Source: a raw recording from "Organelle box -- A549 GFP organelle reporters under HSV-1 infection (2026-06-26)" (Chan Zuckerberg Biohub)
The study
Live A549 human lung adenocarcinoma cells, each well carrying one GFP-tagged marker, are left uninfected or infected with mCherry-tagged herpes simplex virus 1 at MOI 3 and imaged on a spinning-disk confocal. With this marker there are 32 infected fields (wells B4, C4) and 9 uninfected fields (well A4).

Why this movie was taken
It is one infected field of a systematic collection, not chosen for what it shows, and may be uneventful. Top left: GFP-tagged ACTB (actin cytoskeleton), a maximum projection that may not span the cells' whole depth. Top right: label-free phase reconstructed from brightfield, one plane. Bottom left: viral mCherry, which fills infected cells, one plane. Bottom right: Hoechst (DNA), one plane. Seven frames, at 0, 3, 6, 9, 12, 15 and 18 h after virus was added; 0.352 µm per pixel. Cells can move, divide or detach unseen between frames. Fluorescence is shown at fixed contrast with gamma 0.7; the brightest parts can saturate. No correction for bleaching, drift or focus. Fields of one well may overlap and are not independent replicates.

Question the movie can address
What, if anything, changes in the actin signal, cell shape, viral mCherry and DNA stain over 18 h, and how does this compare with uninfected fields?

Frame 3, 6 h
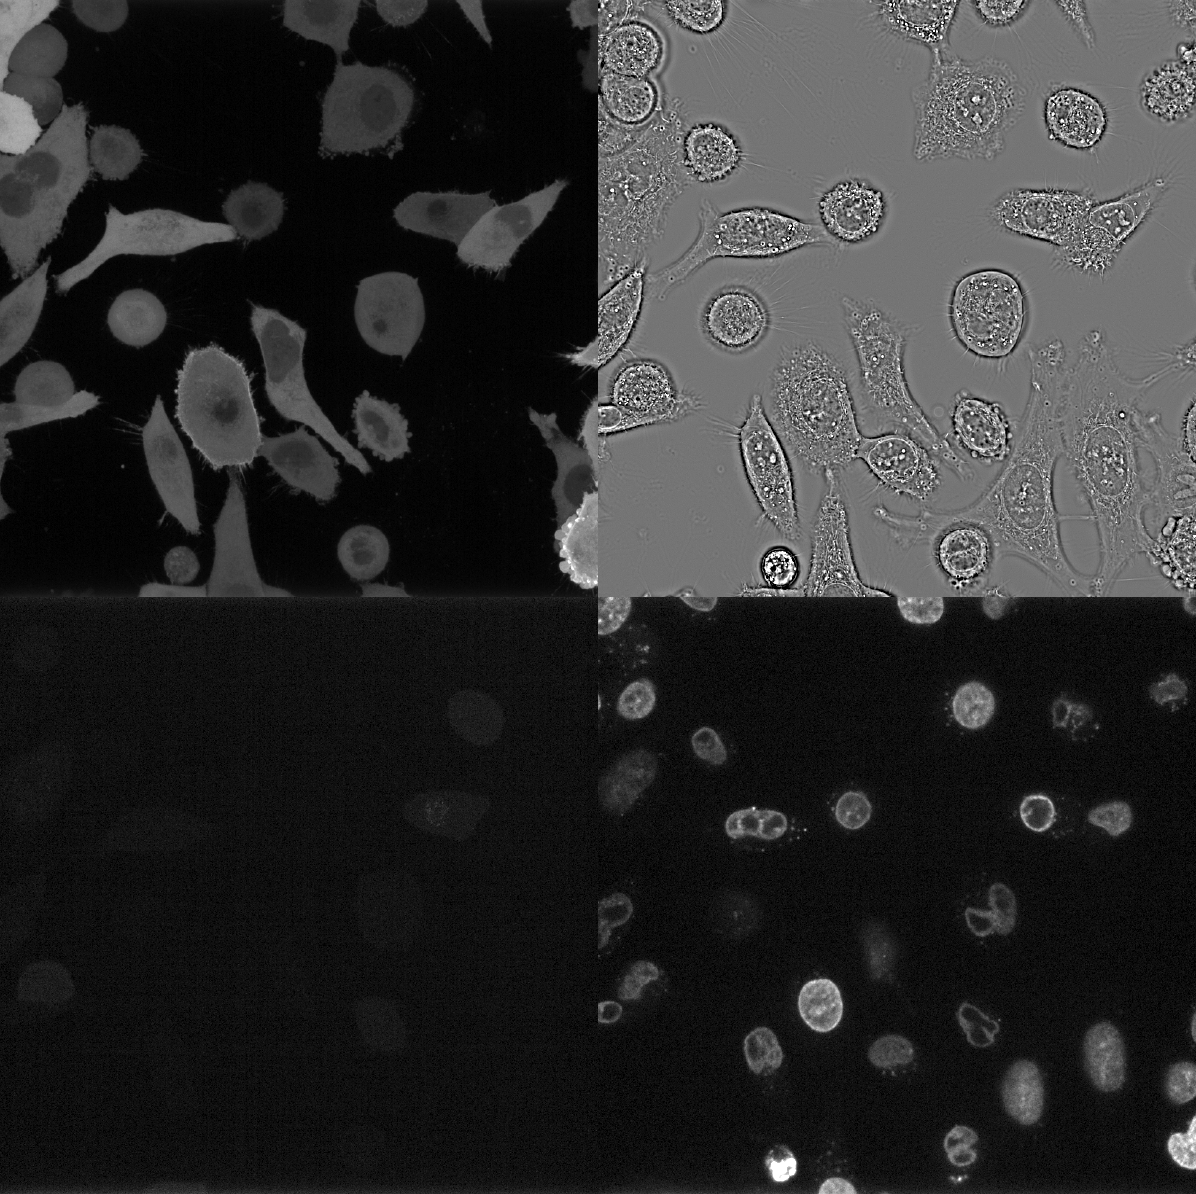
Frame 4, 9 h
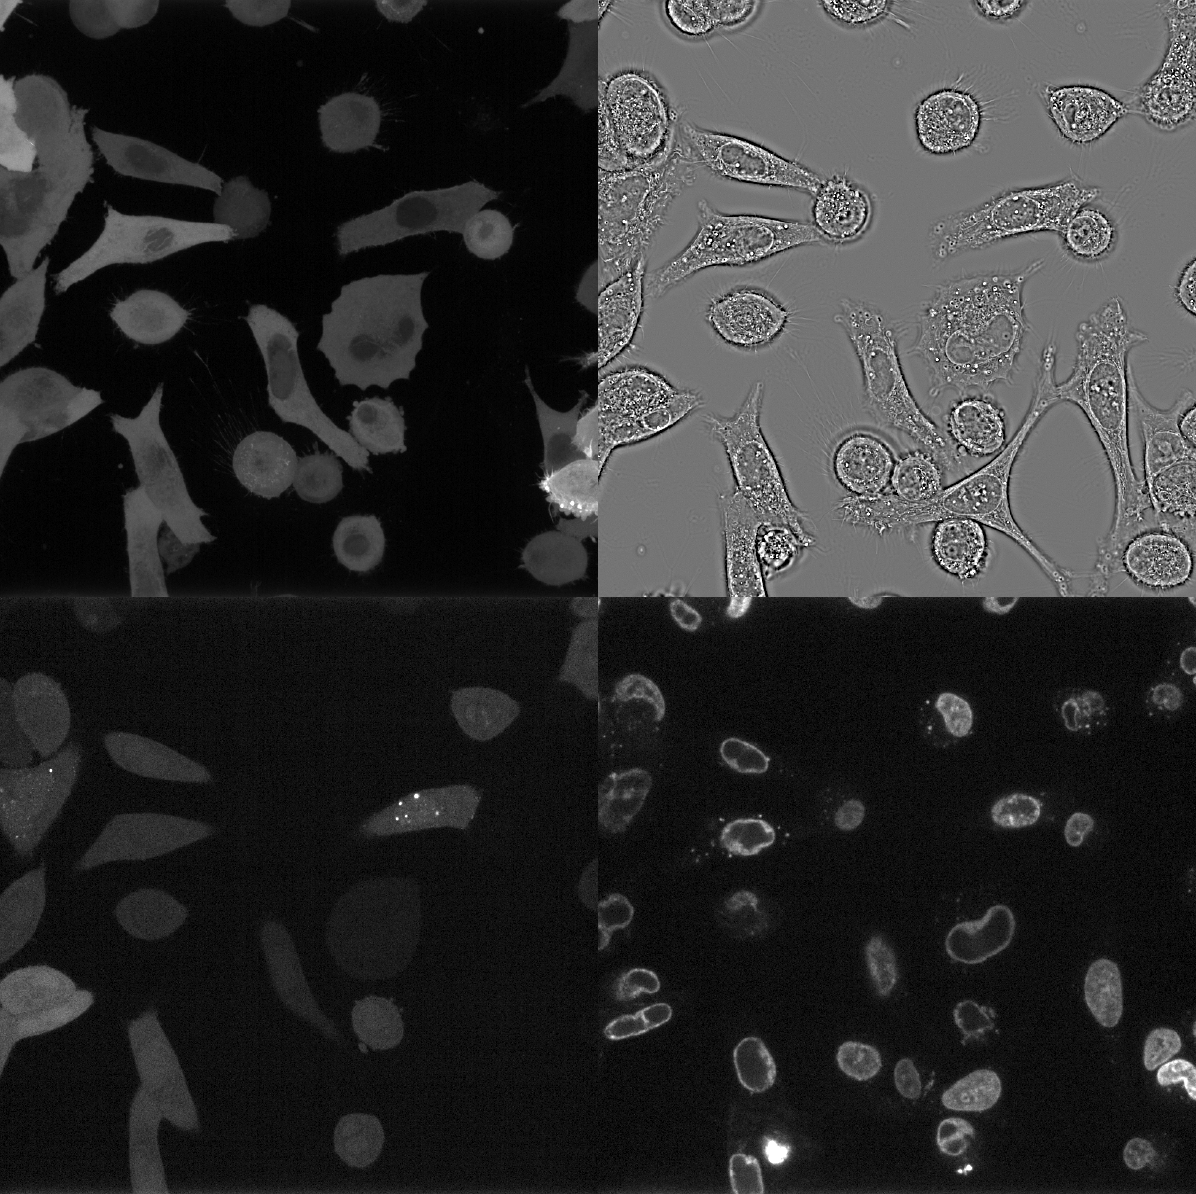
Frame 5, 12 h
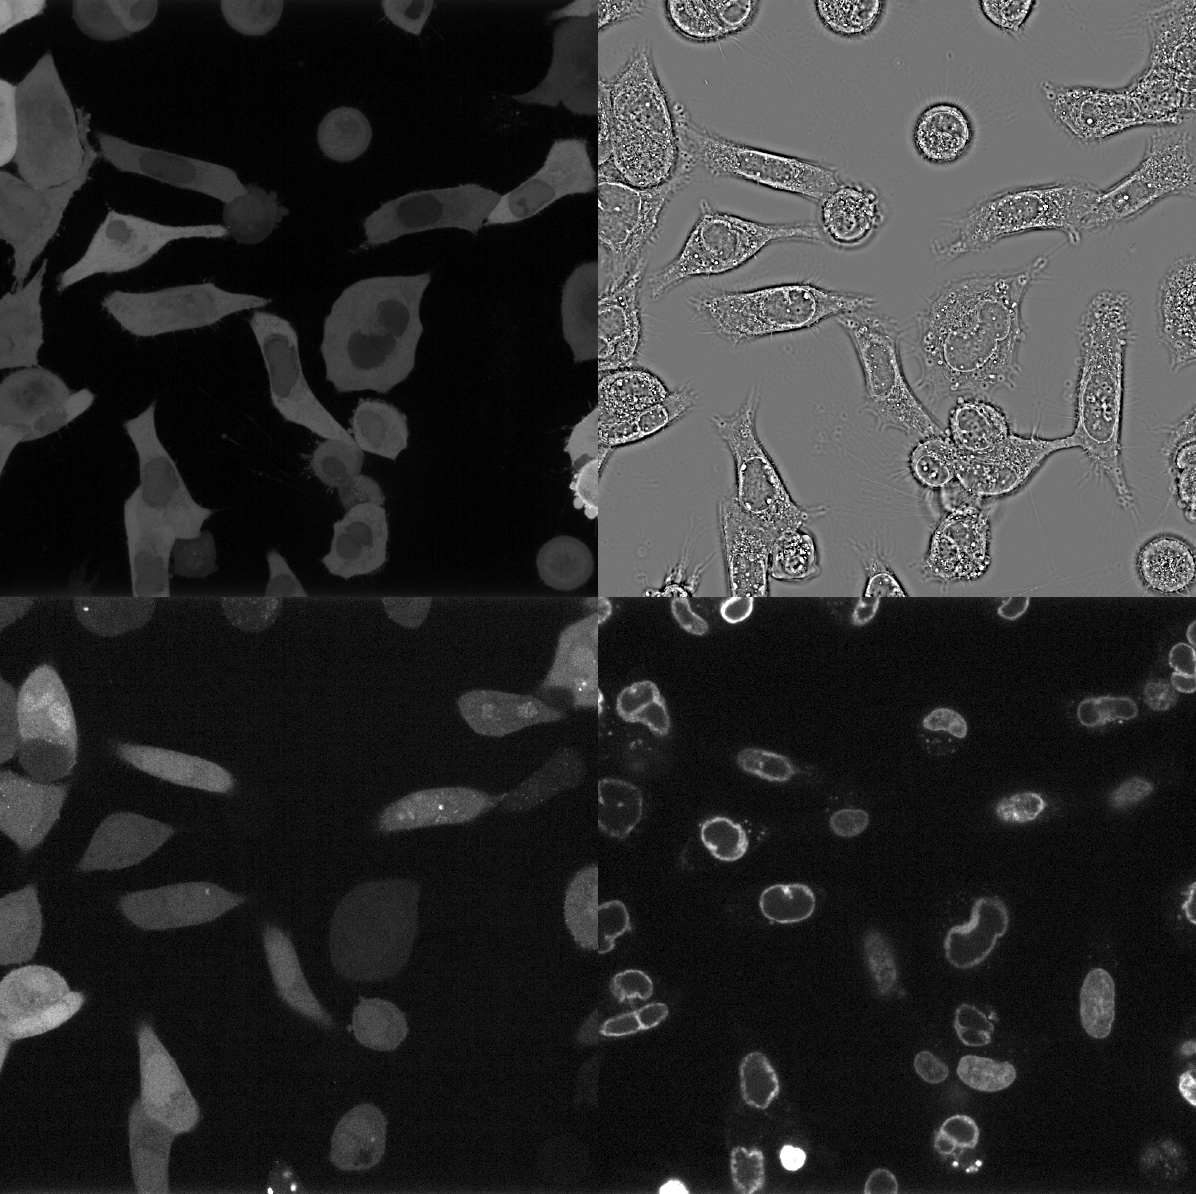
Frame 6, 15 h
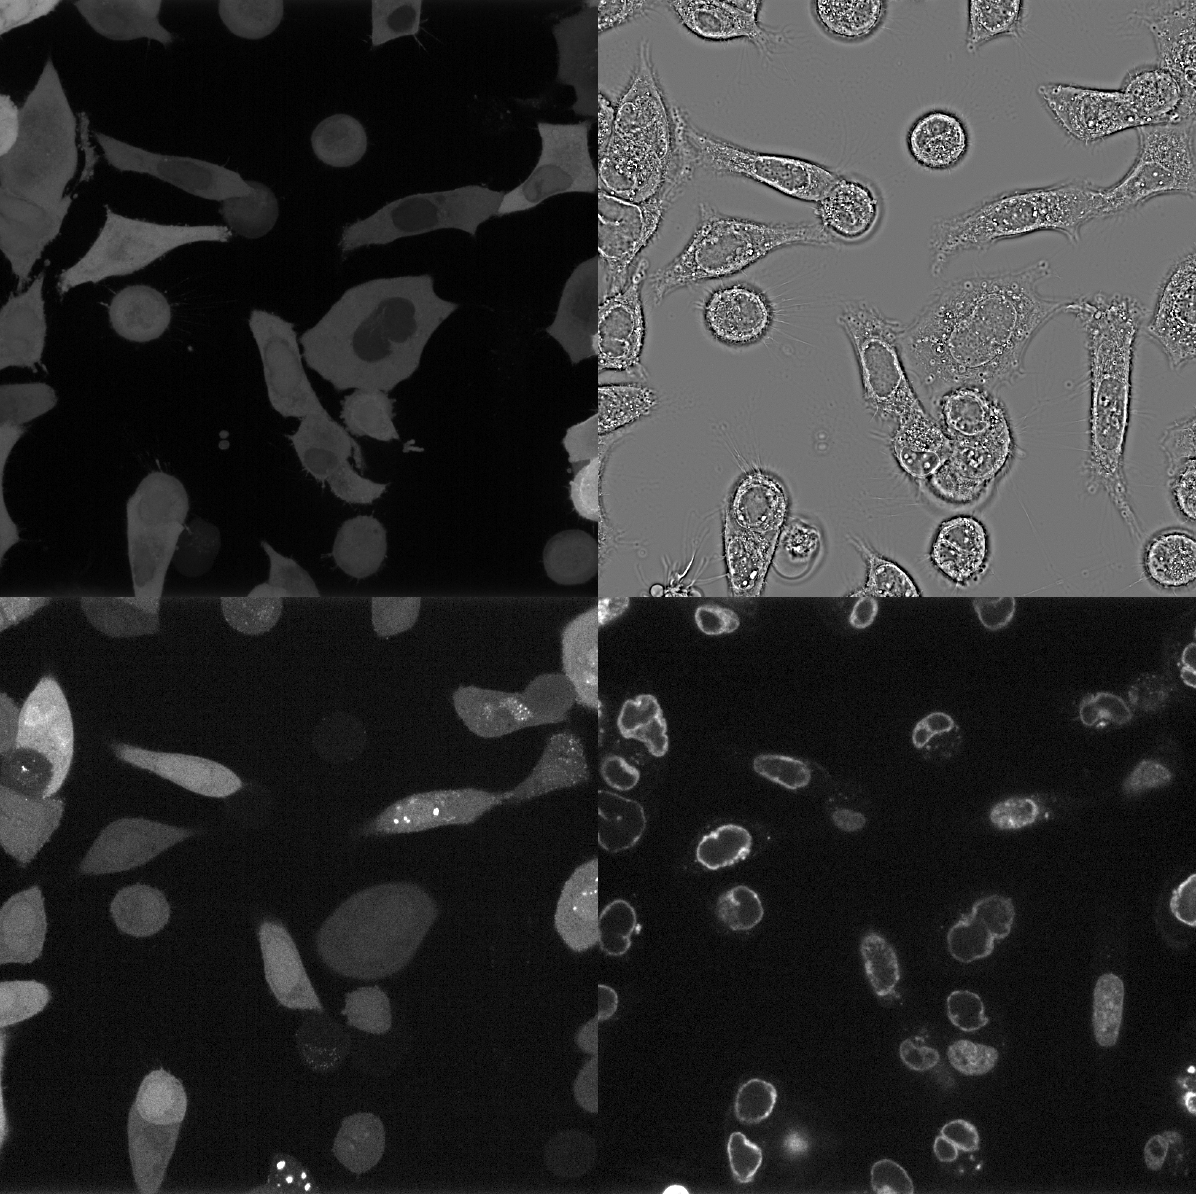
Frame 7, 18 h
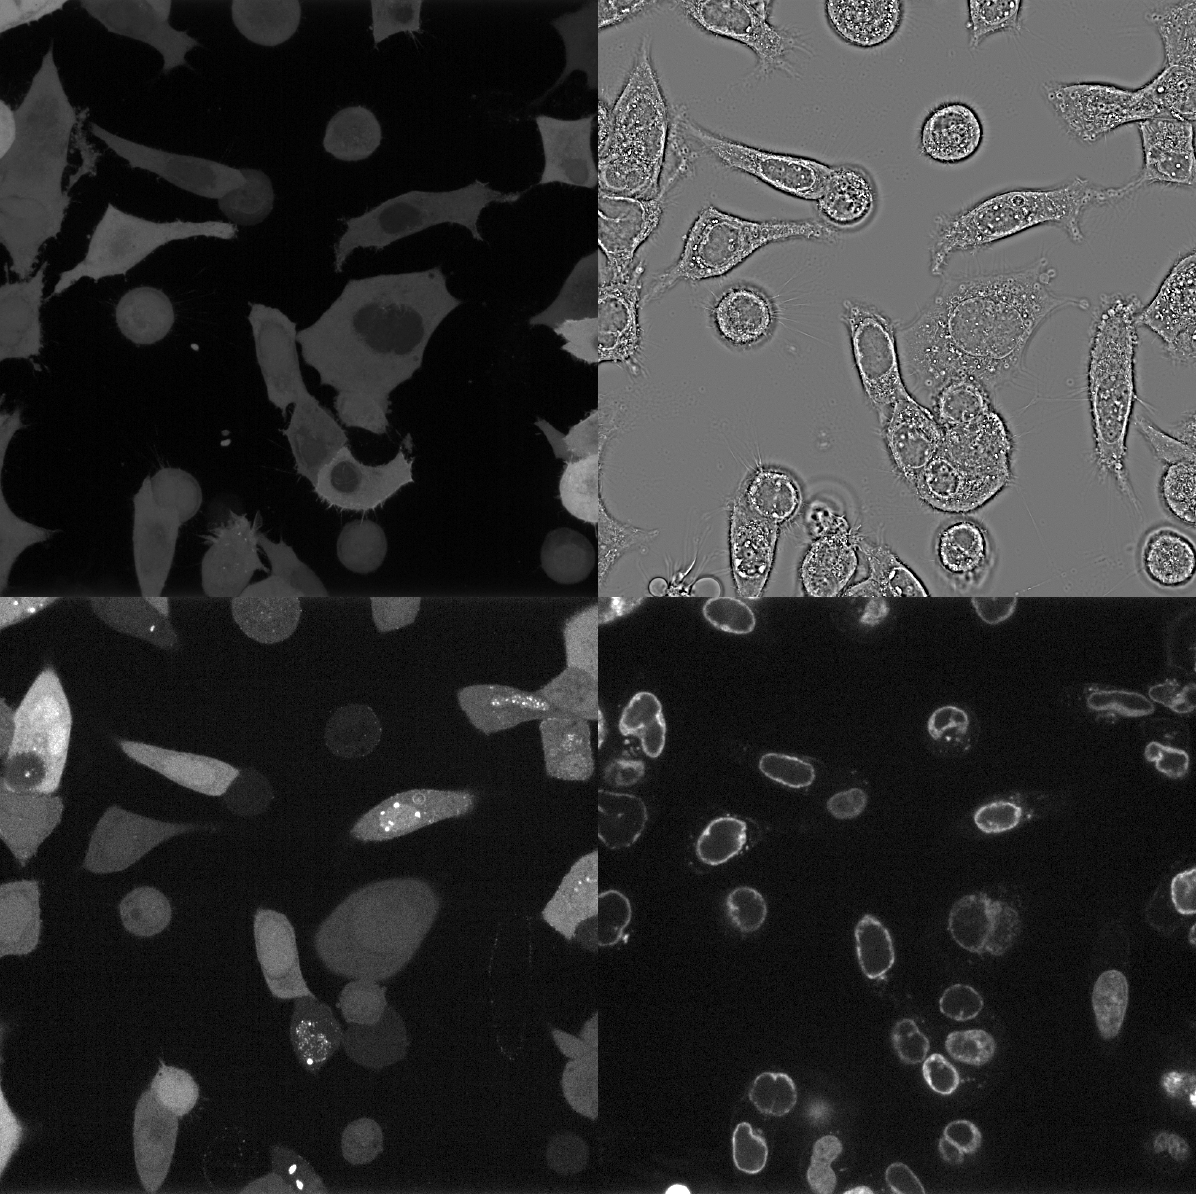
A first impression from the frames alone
Chromatin rim and viral reporter come apart in single cells. Seen: the crescent cell has a rimmed nucleus with no detectable mCherry at 18 h, while a GFP-dark cluster neighbour is mCherry-positive with a filled nucleus. Rims are 0-8% in uninfected fields. Known: replication compartments displace host chromatin. Inference: either the reporter is late or weak in some genomes, or chromatin is remodelled without full expression, as in a stalled infection. Scoring infection by mCherry alone would miss such cells.

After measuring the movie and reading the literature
Infected-looking nuclei that lack the viral fluorescent signal
In herpes-infected wells 14 cells were seen with DNA pushed to the edge of the nucleus but no clear viral red signal; 12 appeared to turn red by the next picture, one was filmed this way only once at the end, and one stayed dark for 12 hours.

What is not tested comes first: no stain, z-stack, inhibitor or later frame exists here, so the cause of any rimmed, dark nucleus is inferred.

When herpes simplex virus replicates, it pushes host DNA to the nuclear edge, and Hoechst looks like a ring. The first reader saw a ring in a crescent cell without mCherry, beside an mCherry-positive cell with a filled nucleus. Both are there at 18 h. The crescent's rim ratio is 3.57; 0 of 330 uninfected nucleus-frames exceed 1.5. Its nuclear mCherry, +1.78 grey, lies within the uninfected range (maximum 2.57) but above its 95th percentile, so a weak signal is possible. The neighbour reads 37.6 against 15.9 for background. The crescent's nucleus is unresolved at 12 and 15 h: one frame, one cell.

The neighbour is ordinary. Its mCherry rises while its nucleus is still filled, and mCherry first is the commonest order among tracks, 39 against 9 rim first and 29 in the same frame.

Dark rimmed nuclei are rare: 11 of 235 rimmed nucleus-frames at 9-18 h, 2 of 69 at 18 h. Across four infected fields I group them into 14 cells. Twelve seem to gain mCherry within 3 h, nine by automatic track, one link doubtful, and three by eye, two faintly. A late or weak reporter is thus the best account of the crescent, at about 65%. Against it, only 2 of the 12 had rims above 1.5, and the crescent's outcome is not filmed.

One C4_9 cell does not fit lateness. It is rimmed at 6-18 h (1.99 to 2.79) with mCherry always inside the uninfected range. Two measurements weaken it: the 9-12 h link spans 65 px and is inferred, and its integrated Hoechst falls from 99 to 57, below the 5th percentile (94) of rimmed positive nuclei. It may be stalled, carry a dark virus, or be a failing cell.

Could the data handling do this? GFP is a projection but was not used for the rim or mCherry. Those are single slices, not averaged; a different mCherry plane could hide signal. A focal-plane origin of the rim is unlikely, though control nuclei had softer edges. The fixed display scale with gamma limits sensitivity to faint mCherry.

The nearest paper opened, PMC6832731, shows marginalization concurrent with compartment growth; PMC6570482 shows reporter-negative cells with viral transcripts. What is left is a small count and one candidate cell. In these four fields, mCherry alone would miss 2 of 69 rimmed nuclei at 18 h.

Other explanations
Crescent cell / C4_9 cell, judged probabilities; with late or weak reporter at 65% / 5% each column sums to 100%.

1. Stalled infection, chromatin moved but reporter not made: 10% / 25%. For: 12 h persistence of the C4_9 cell. Against: no independent viral marker in either; n=1 persistent cell.
2. Virus with a lost or silent reporter: 5% / 25%. For: rare and permanent. Against: at MOI 3 several genomes per cell should mask it; reporter genetics are not in the record.
3. Non-viral nuclear change (apoptotic ring, dying cell, mitotic condensation): 12% / 38%. For the crescent: bright thick ring, 17 of 132 rimmed nuclei at or above its intensity, small Hoechst bodies beside it. For the C4_9 cell: dim, falling Hoechst and rounding. Against: 0 of 330 uninfected nucleus-frames have rim >1.5; the crescent is spread with filaments and the C4_9 cell was spread when first rimmed and kept GFP.
4. mCherry slice misses the cell: 5% / 5%. For: one slice, and the record does not say it is the Hoechst plane. Against: mCherry outlines fit touching neighbours.
5. Optical plane of a filled nucleus makes the rim: 3% / 2%. Against: 0 of 330 control nucleus-frames above 1.5. Limit: control nuclei have softer edges than infected ones, so planes were not fully matched.

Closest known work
Nearest: PMC6832731 (opened at passages). Live Hoechst and EYFP-ICP4 in HSV-1-infected Vero cells; compartment growth and chromatin marginalization are concurrent. Same: Hoechst pushed to the rim. Differs: an immediate-early reporter in the compartment; passages read do not report rimmed cells lacking reporter.
PMC6570482 (opened at passages): ICP4-YFP-negative cells still carry viral transcripts (abortive), and onset times vary. Same: reporter-negative is not uninfected. Differs: no chromatin readout.
PMC10901367 (opened at passages): early YFP and late mCherry-VP26 in single cells, dose-dependent onset. Differs: no chromatin.
PMC10374626 (opened at passages): abortive, secondary and primary infection classes. Differs: fixed smFISH/4i.
PMC5977213 (opened at passages): non-fluorescent plaques counted as recombinants of two reporter viruses. Differs: co-infection, plaques.
PMC7948757 (opened at passages): dual-reporter staging virus, cites chromatin displacement. Differs: no rim-versus-reporter count in passages read.
PMC8673650, PMC13757682 (opened at passages): marginalization background.
PMC5378911, PMC9973336 (not opened; abstracts).
Left as new: a count of rimmed but reporter-dark A549 cells (14 cells in 4 fields) and one candidate persistent case.

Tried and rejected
Early chromatin shift before the reporter: mCherry-dark nuclei at 3 h have higher rim ratios in four infected fields (0.67-0.80) than in two uninfected (0.44, 0.53), but sharper edges too (0.21-0.29 against 0.14-0.18), and sharpness matching left 0 control nuclei at 3 h and 1 at 6 h. Not claimed.

'Rim always precedes mCherry': rejected; 39 tracks mCherry first, 29 same frame, 9 rim first, 3 rim only. Orders depend on cuts and 3 h sampling.

'Three rim-only cells': two of the three tracks end at 9 h, and mCherry is seen at both places at 12 h; one remains.

'mCherry exactly at background in the crescent': narrowed to 'within the uninfected range, upper tail'.

Other dark late objects in C4_0 (201,545; 221,513; 228,550) are unrimmed and were not counted as cases.

